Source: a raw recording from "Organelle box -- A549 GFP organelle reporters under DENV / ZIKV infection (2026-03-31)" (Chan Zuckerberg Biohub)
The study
Live A549 human lung adenocarcinoma cells, each well carrying one GFP-tagged organelle marker, were imaged in 3D every 6 hours on a spinning-disk confocal, either uninfected (two replicate wells) or infected with Dengue or Zika virus. The collection allows organelles and cell shape to be compared across these conditions. With this marker there are 18 uninfected, 9 Dengue and 9 Zika fields.

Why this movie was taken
It is one uninfected control field, from well A5; nobody selected it for what it shows, and it may be uneventful. Left: GFP-tagged CLTA, a marker for clathrin-coated vesicles, as the archive's maximum projection, which may not span the full cell depth; shown with gamma 0.7 and fixed contrast, so the brightest parts can saturate. Right: one plane of label-free phase reconstructed from brightfield, same field. Scale 0.352 µm per pixel. Only 4 frames, at 0, 6, 12 and 18 h after the first; filming began a few hours after virus was added to the infected wells. Cells can move, divide or detach unseen between frames. No bleaching, drift or focus correction was added. Virtual-stain channels are not shown.

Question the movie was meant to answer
In uninfected cells, how do the CLTA signal's distribution and brightness, and the cells' number, shape and arrangement, compare across the four time points?

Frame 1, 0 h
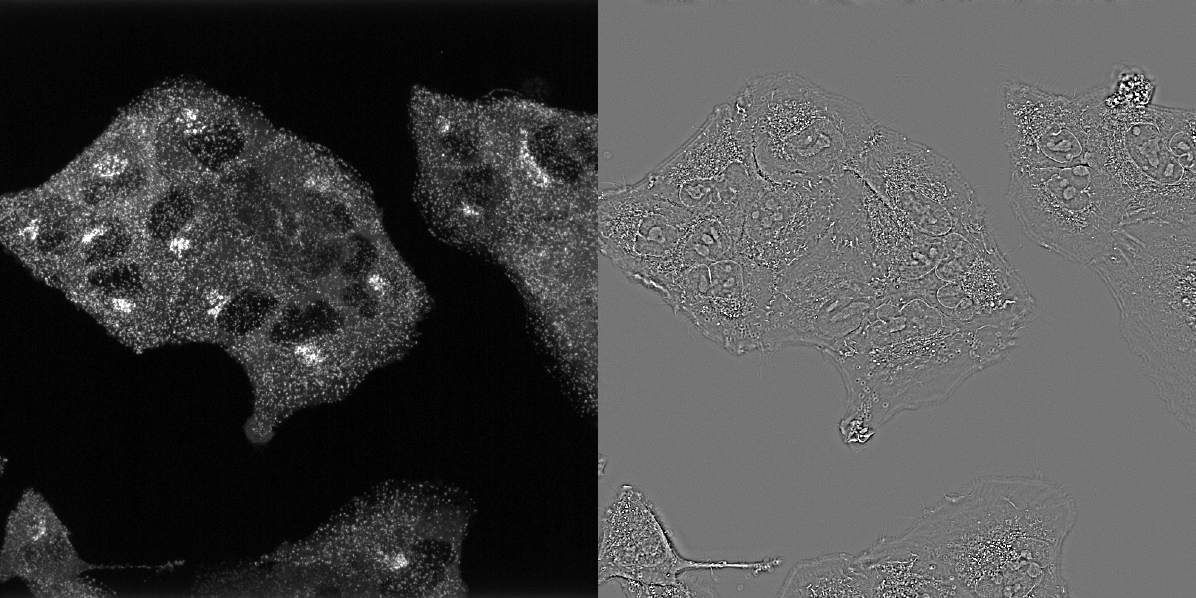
These A549 lung epithelial cells are running steady clathrin traffic. Clathrin triskelia, each three heavy chains with light chains such as CLTA, move between a soluble cytosolic pool and coats that bud vesicles from the plasma membrane, the trans-Golgi network and endosomes. In other work individual coated pits form and uncoat within a minute or two, so frames 6 h apart can report only how clathrin is shared among these sites, not single vesicles. Dengue and Zika viruses commonly enter by clathrin-mediated endocytosis, and this uninfected field gives the baseline for comparison.

At 0 h, CLTA shows its usual two populations. Fine puncta cover each cell out to its edges, most likely coated pits and vesicles, and they also appear across the dark nuclei because the projection includes membrane above or below them. Many cells also hold a bright cluster beside the nucleus, probably trans-Golgi and nearby endosomes. Haze between puncta fits soluble clathrin.

About a dozen cells form a cohesive, well-spread island, with neighbours at the field edges. Phase shows intact nuclei with prominent nucleoli and no obvious mitotic rounding, so the cells appear to be in interphase. The island has a narrow tail ending in a granular mass, and a small neighbour extends a thin process, possibly a retraction fibre; the free space leaves room to spread.

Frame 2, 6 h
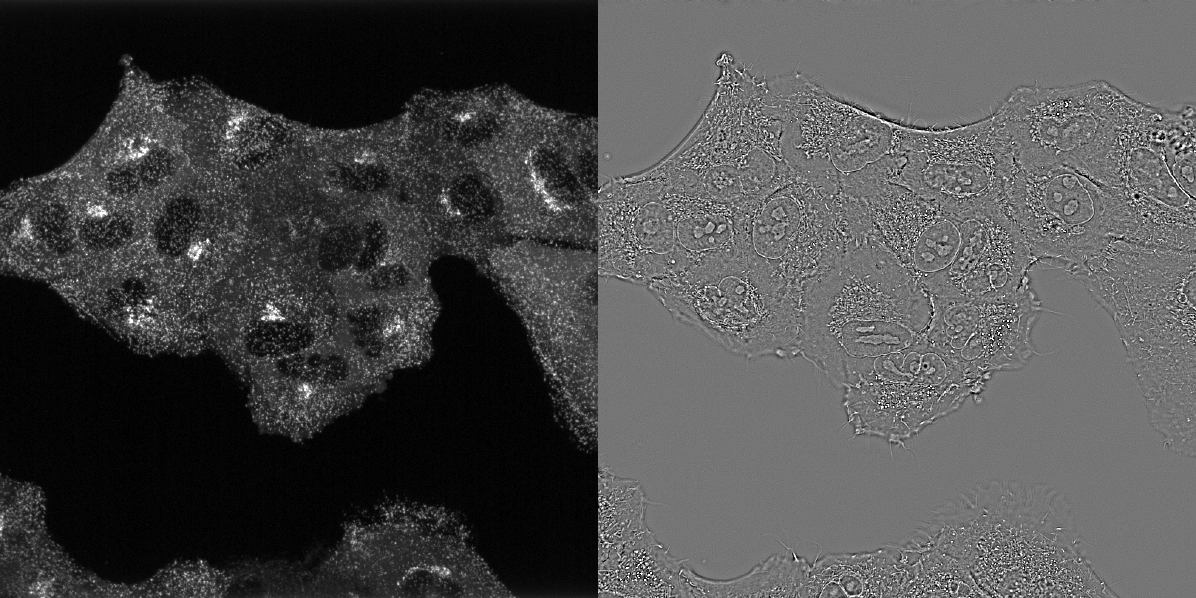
The island has joined the neighbouring group, closing the gap between them into one continuous sheet, as expected when spreading epithelial cells meet and stay in contact. The sheet's free border now bridges the former gap in a smooth concave arc, a shape that often reflects contractile actin pulling between anchored cells, though actin is not labelled here. Elsewhere, the narrow tail has given way to a broad, spread margin, a new pointed corner has been drawn out, and the cells along the lower edge have spread into a nearly continuous band, with one extending a ridged, fan-like lamella.

CLTA keeps both populations through this rearrangement, but not in equal measure. Puncta reach the new margins and stay as densely spaced as before, about 0.21 per µm² of cell, so the cells go on forming coats over the membrane they have spread. Most nuclei still have a bright cluster alongside, yet the brightest clusters stand about a tenth less above their surroundings and are less extensive, and the typical CLTA signal is about 7% lower. Clathrin may be leaving the juxtanuclear pool as cells flatten, but bleaching or a change in cell thickness would also lower the signal. Phase shows no rounded mitotic cells, but nuclei have shifted too far to match them all, so divisions between frames cannot be excluded.

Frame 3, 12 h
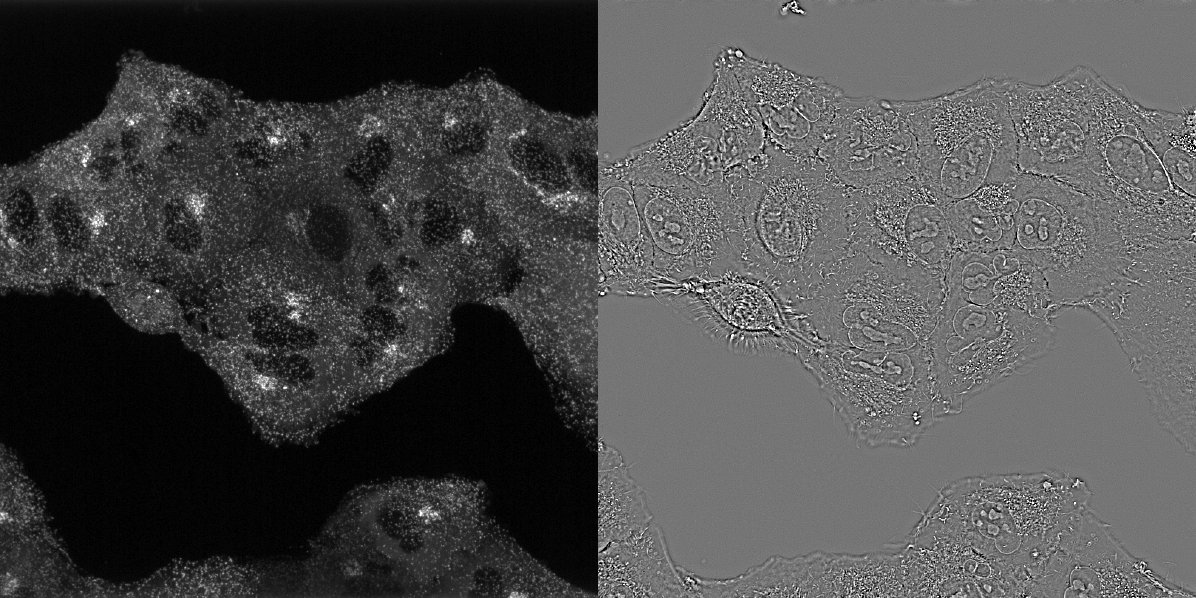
One cell on the sheet's lower-left margin has probably entered mitosis. Where a flat cell with a bright juxtanuclear CLTA cluster lay at 6 h, a contracted, lens-shaped cell now sits, fringed by fine processes resembling retraction fibres. Its CLTA is an even haze with scattered puncta, without a nuclear shadow or compact cluster. This fits nuclear envelope breakdown, which lets soluble clathrin fill the cell, and the Golgi dispersal known from other dividing cells. Chromosomes are not resolved, so detachment or early death remains possible.

Its neighbours stay spread and joined. The upper concave margin has filled outward, with nuclei now close behind it, and the fan-like lamella below has given way to a more angular edge, so protrusion is being redistributed.

Interphase cells keep their puncta at unchanged density, and their juxtanuclear clusters continue the decline begun by 6 h: the brightest stand about an eighth less above their surroundings. The typical CLTA signal falls too, by about 8%, so much of this is a general dimming rather than clathrin leaving the trans-Golgi alone; bleaching and cell thickness could contribute. One central cell remains dim, as in the earlier frames, probably from low tagged-CLTA expression.

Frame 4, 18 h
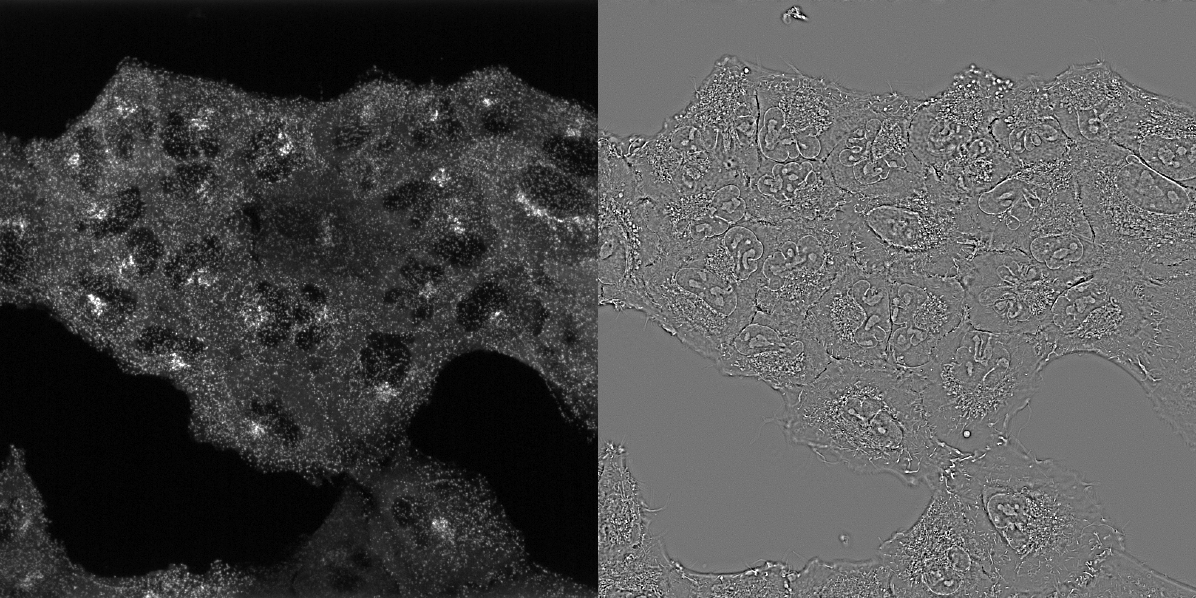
The sheet has become more crowded and its cells have joined the group below. The two borders now touch at a narrow junction, where a spread cell of the lower group reaches the sheet with the tip of a dimmer, pointed neighbour beside it, leaving curved free edges on either side. Cell protrusion and adhesion have probably made this bridge, as they made the first.

The sheet's nuclei rise from roughly 18 to at least 24, while its area grows only by about a sixth since 12 h. This fits proliferation, though cells moving in from outside the field could contribute. More than half of the nuclei are now lobed or folded, against a minority at 6 h, and their CLTA shadows are divided in the same way. In other epithelial cells nuclear folds become commoner with density [PMC13650492], so crowding is a plausible cause here. The contracted cell on the lower-left margin is gone, replaced by flat interphase cells with compact CLTA clusters. Completed division and re-spreading would explain this, but no daughters can be traced, so mitosis remains probable and loss by detachment possible.

Puncta still reach every margin at the same density and most nuclei have a cluster alongside, but the clusters have not recovered: the brightest stand about a quarter less above their surroundings than at 0 h, and most of that loss had come by 12 h. The typical signal has levelled off. The central dim cell stays dim with its cluster now on the opposite side of the nucleus, supporting low tagged-CLTA expression rather than lost clathrin structures. Coated-pit density thus holds steady while the cells multiply and rearrange, and the juxtanuclear clusters remain fainter.

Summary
Clathrin cycles between soluble triskelia and coats on the plasma membrane, trans-Golgi network and endosomes. As this A549 epithelium grows, its cells keep both CLTA populations: the density of puncta is unchanged, while the juxtanuclear clusters, probably trans-Golgi and endosomal, become fainter. At 0 h, an island of about a dozen spread cells lay apart from its neighbours, with CLTA puncta out to the margins and bright clusters beside many nuclei. By 6 h the island had joined the group beside it, leaving a smooth concave border that filled outward by 12 h. At 12 h, one contracted marginal cell with diffuse CLTA and no compact cluster was probably in mitosis. By 18 h, flat cells occupied its place, the sheet held more, closely packed nuclei, many of them lobed, and it met the lower group at a narrow junction. Protrusion, adhesion and probably proliferation explain this growth, but 6 h gaps hide individual divisions and all single-vesicle dynamics.

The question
The movie answers partly. All four frames show CLTA puncta throughout the cells, at about 0.21 per µm², and clusters beside most nuclei. The brightest clusters lost about a quarter of their contrast over 18 h, mostly by 12 h and without recovery; the typical signal fell about 15% by 12 h and then held. Three other uninfected fields lost 19–29% of cluster contrast by 18 h, so the change is not peculiar to these cells, but bleaching, cell thickness and a real shift of clathrin cannot be separated, and saturation at 0 h makes the loss a minimum. Cells covered about 41% of the field at 0 h and 62% at 18 h. Sheet nuclei numbered roughly 18 at 6 and 12 h and at least 24 at 18 h; earlier growth from the island was largely merging. Cells mostly stayed flat and joined, becoming more crowded by 18 h, with contraction evident only in one cell at 12 h. Separate groups at 0 h became one sheet at 6 h and touched the lower group at 18 h. One field cannot show how typical these arrangements are.

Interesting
1. A large-nucleus cell near the field edge, apparently the same in all frames, keeps a long CLTA arc along its nucleus instead of a compact cluster. It could be a polyploid cell with an extended Golgi. Persistence is fairly clear; ploidy is a guess. DNA content and TGN46 staining would test it.

2. One central cell stays dim, apparently from 0 to 18 h, with a faint cluster while neighbours remain bright. Low tagged-CLTA expression is likely, but identity across frames is only moderately certain. Faster tracking, total clathrin staining and transferrin uptake would separate low tagging from reduced endocytosis.

3. More than half of the nuclei are lobed or folded at 18 h, against a minority at 6 h, as the sheet crowds. Phase outlines and CLTA shadows agree, and another field of this well also shows lobed nuclei at 18 h, so the shapes are fairly certain. Crowding may deform them, as folds increase with density in some other epithelial cells [PMC13650492], or some may be recent daughters; the cause is a guess. Lamin staining in 3D, with seeding density varied and division followed by frequent imaging, would distinguish these.

